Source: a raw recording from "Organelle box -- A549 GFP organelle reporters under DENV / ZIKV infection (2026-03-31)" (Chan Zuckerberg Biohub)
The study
Live human A549 lung adenocarcinoma cells, each well carrying one GFP-tagged organelle marker, were imaged in 3D every 6 h on a spinning-disk confocal in two uninfected wells, a Dengue-virus well and a Zika-virus well. With this marker there are 17 uninfected, 9 Dengue and 9 Zika fields. Fields of one well may overlap and are not independent replicates.

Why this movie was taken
It is one uninfected control field (well A3), a comparison for the infected wells, and was not chosen for what it shows. Left: GFP-EEA1, a marker for early endosomes, as a maximum projection that may not span the whole cell depth; gamma 0.7, and the brightest parts can saturate. Right: label-free phase, one plane, of the same field. Contrast is fixed across the set. There are only 4 frames, at 0, 6, 12 and 18 h after the first; 0.352 µm per pixel. Filming began a few hours after virus was added to the infected wells. There is no nuclear or infection channel, and no added correction for bleaching, drift or focus. Cells can move, divide or detach unseen between frames.

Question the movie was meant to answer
Without virus, do the EEA1 signal and the cells' number, shape and arrangement change over 18 h, and if so how?

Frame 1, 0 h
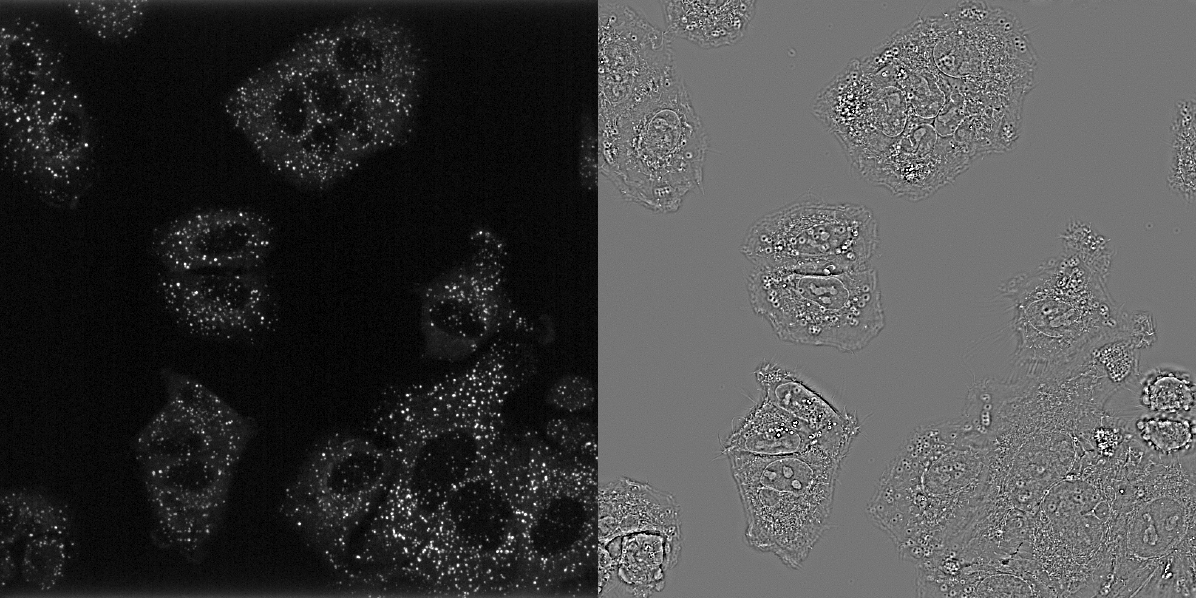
These A549 lung epithelial cells continually take up membrane and fluid, and their early endosomes receive and sort that cargo. In other work, EEA1 docks on these endosomes by binding active Rab5 and the lipid PI3P, then tethers them so that they fuse; cargo goes on to recycling or degradation. GFP-EEA1 therefore reports where this machinery sits on membranes, not uptake itself. Dengue and Zika viruses enter through endosomes, so these virus-free cells show how far the compartment and the culture change on their own over 18 h.

At the start the endosomal system looks well populated and dispersed: each cell holds many separate EEA1 puncta throughout its cytoplasm, over a faint haze that is probably unbound cytosolic protein. Nuclei exclude the haze, and the few puncta over them probably lie above or below, merged by projection. Puncta are brighter and denser in the large, spread cells of the biggest island than in the three-cell group, perhaps reflecting unequal expression or cell thickness.

The culture is subconfluent, with flat cells in small islands and open substrate for spreading and division. Two rounded cells beside the biggest island still carry puncta; they could be newly divided daughters or detaching cells, which later frames may settle.

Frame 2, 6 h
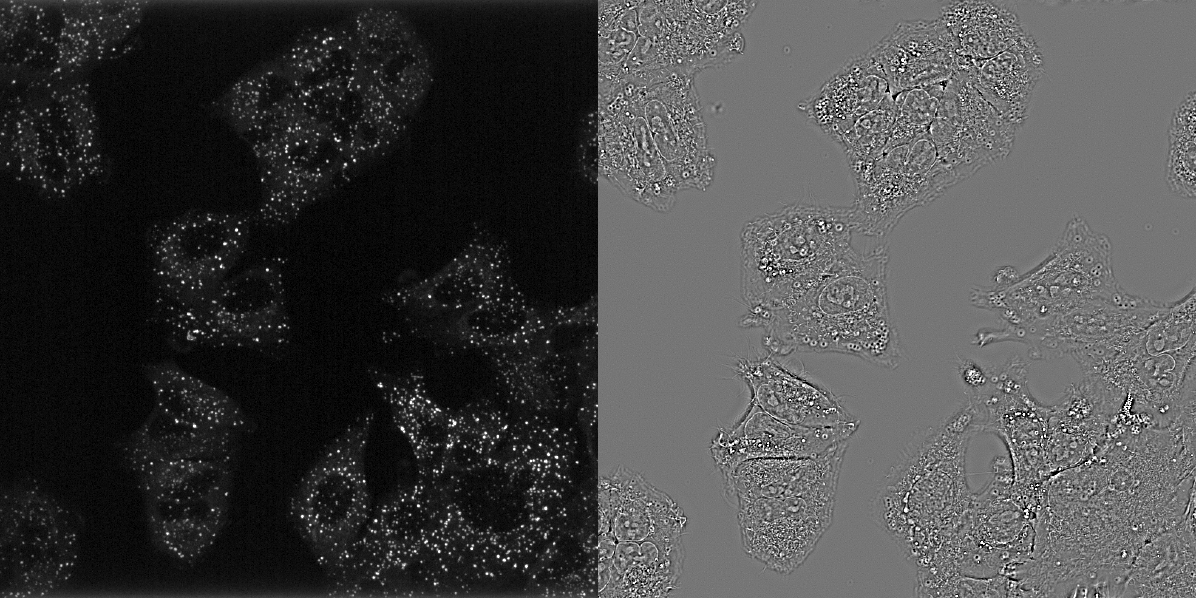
The virus-free cells have probably divided as well as crawled, while their early endosomes stay as many separate puncta around nuclei, with no obvious clustering or enlargement. Endosomes probably keep fusing, dividing and moving on microtubules, but 6 h gaps hide this; individual puncta cannot be matched.

The two rounded cells are gone from beside the biggest island. Flat cells with finer, dimmer puncta now bridge it to the cell above, and two closely apposed nuclei lie about 20 µm from where the pair sat. This favours daughters respreading over dying cells, though detachment and migration of neighbours remain possible. Two compact cells likewise lie side by side where one large spread cell was in that island, and abutting nuclei replace a single one in the upper-left group; division fits both.

Open gaps flank the two compact cells. Cells retract as they round for mitosis, so division may have opened these gaps, although ordinary actomyosin contraction would look the same. The upper island has meanwhile spread toward the two-cell pair, and their thin margins already touch around a small patch of bare substrate. Cells cover about 60% of the field, up from 53%, with EEA1 puncta equally dense per area, so endosomes fill the new cytoplasm; the biggest island's remain brightest.

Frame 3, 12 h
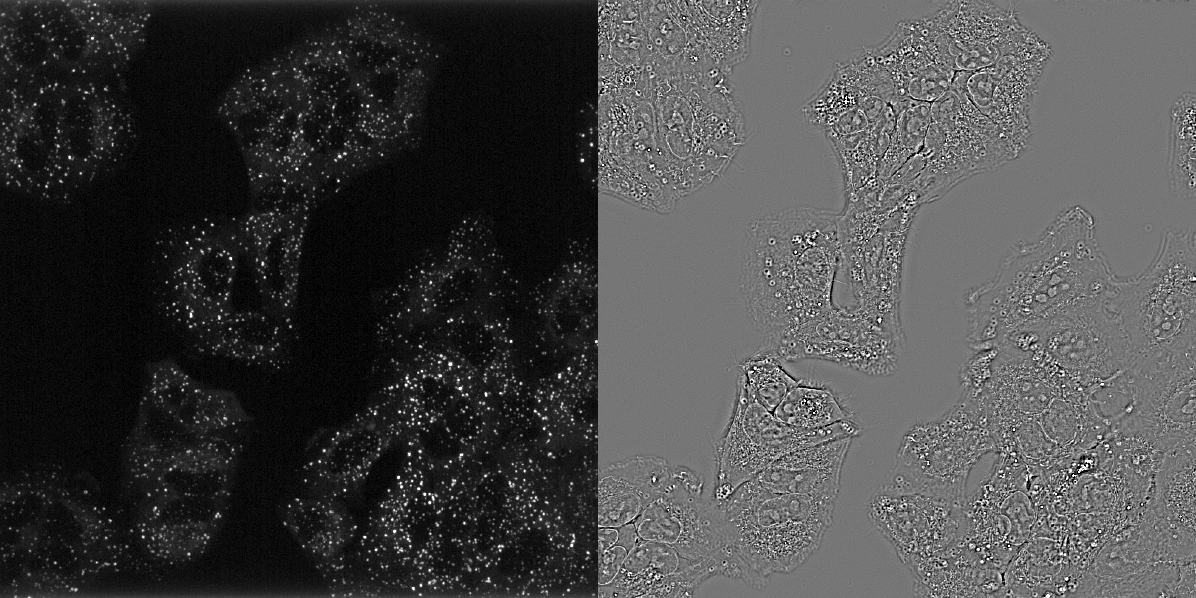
The virus-free culture is closing up: cells of the biggest island have spread back over the wide gap seen at 6 h and narrowed the second to a slit, so that loss of contact was reversible. The two compact cells beside these gaps have flattened, as daughters would after division. The thin bridge from the upper island to the pair has become a broad link, with an elongated nucleated cell lying along the pair's side. The pair's lower margin now touches the tip of the three-cell group, and the lower-left group touches its other end, so edge contacts already link all four. Actin-driven spreading probably closes the gaps, with cadherin junctions then stabilising the contacts. Cells now cover about two thirds of the field.

Growth probably adds to this. Two smaller cells now lie where one spread cell sat at the biggest island's edge, and compact cells share a sharp border atop the three-cell group. Division fits both, but neighbours moving in could look the same.

Early endosomes remain discrete, scattered and nucleus-sparing, including in the bridging cell, so EEA1 recruitment persists as cells reshape. The upper island's puncta are only about a tenth dimmer than at 6 h and close to their 0 h level, so this is probably variation in focus or thickness; the biggest island's stay brightest.

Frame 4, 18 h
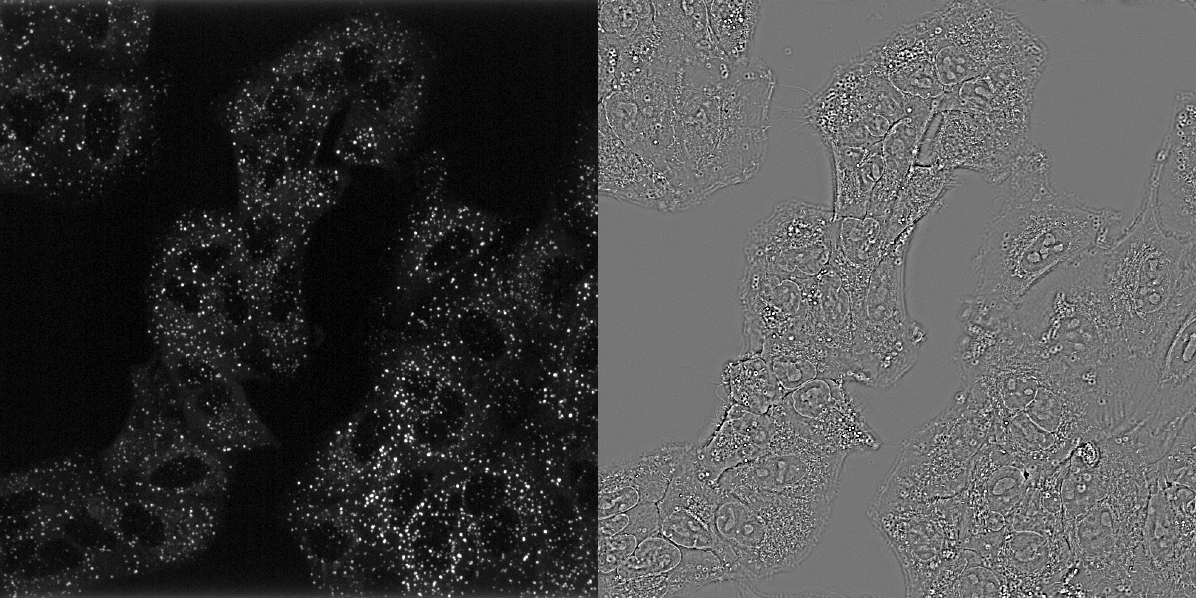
The virus-free cells continue to knit the culture together. The edge contacts linking the upper island, the pair below, the three-cell group and the lower-left cells have broadened into a continuous chain, and the last slit in the biggest island has filled. The topmost cell of that island sends a lobe to the upper island's corner, so spreading is probably creating another contact. Cells cover about 74% of the field.

Closure isn't uniform: a narrow slit now separates cells inside the upper island. The cell bordering it holds fewer but brighter EEA1 puncta gathered near its middle, with no clear nuclear outline, so it may be contracting, or rounding up before division, and pulling from its neighbour.

The former pair's patch now holds about five nuclei against three at 12 h, though cells could have entered from the upper island. Across the field, nuclei countable by eye have risen from about 25 at 0 h to roughly 45, too many for rearrangement alone; division is the likely main source, with some entry from outside.

Elsewhere early endosomes remain discrete and nucleus-sparing. The topmost cell's puncta look brighter around its nucleus, possibly because it is thicker or better focused. Over 18 h, puncta per cell area and their typical brightness hardly change, which argues against marked bleaching; cell-to-cell differences persist, a caution when judging infected wells.

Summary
Early endosomes sort newly internalised membrane and cargo. In other work, EEA1 binds Rab5 and PI3P on them and tethers them for fusion (PMC12162657); GFP-EEA1 reports that recruitment, not uptake. At 0 h these virus-free A549 cells held many scattered puncta around their nuclei, in small islands with open substrate between. By 6 h the two rounded cells had gone from beside the biggest island and flat cells with two apposed nuclei lay nearby, which favours respreading daughters but does not prove it. Gaps had opened around two compact cells, also probably daughters, and the upper island's margin had reached the pair below. By 12 h spreading had largely closed these gaps, an elongated cell had broadened the link to the pair, and edge contacts joined four groups. By 18 h these contacts had widened into a continuous chain and the biggest island's last slit had filled, although a new slit had opened inside the upper island. Migration, spreading and probably division drove this remodelling. Endosomes stayed discrete in nearly all cells and filled each new cell shape, so EEA1 recruitment persisted throughout.

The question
The movie answers largely for this field. Without virus, EEA1 shows no general clustering, enlargement or loss: puncta stay at about 7.5 per 100 µm² of cell and their median brightness changes by only a few percent. Single cells vary more, with brighter puncta in the biggest island's topmost cell and bright, gathered ones beside the upper island's slit at 18 h; thickness, focus or cell state could explain these. Cell shape and arrangement clearly change: contacts open at 6 h, then mostly close as islands join, and cover rises steadily from about 53% to 74% of the field. Countable nuclei rise from about 25 to roughly 45, a hand count; division probably explains most of this, with some entry. Three other uninfected fields from both wells also gained cover without a large change in puncta density or brightness. Uptake, endosome turnover and division rates remain unknown.

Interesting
1. The three-cell group kept dimmer puncta than the biggest island through 12 h, and the difference largely persisted at 18 h. Related cells may inherit a GFP-EEA1 expression level, or differ in Rab5 or PI3P. The difference is fairly certain, its cause is not. Lineage tracking, endogenous EEA1 staining and a PI3P probe would separate these.

2. A cell at the upper island's left corner shows a dense cluster of phase-visible granules in all four frames. EEA1 puncta there are somewhat denser than across the rest of the island but not consistently brighter, so most granules are probably not early endosomes. They could be lysosomes, lipid droplets or lamellar bodies, which A549 cells form in long-term culture (PMC5085087). The persistence is fairly clear, the identity a guess. LAMP1, neutral-lipid and ABCA3 labels would test it.

3. Contacts open and reseal within islands. The 6 h gaps flank probable daughters, and the cell beside the 18 h slit has gathered its EEA1 puncta. Rounding for division may pull cells from neighbours; elsewhere, Rab5 endosomes cluster at the spindle poles as mitosis begins (PMC6163544). Ordinary contractility outpulling weak junctions is the alternative. The gaps are clear, the mechanism speculative. Imaging a DNA label and E-cadherin every few minutes, with and without a block to mitotic entry or myosin II, would test it.

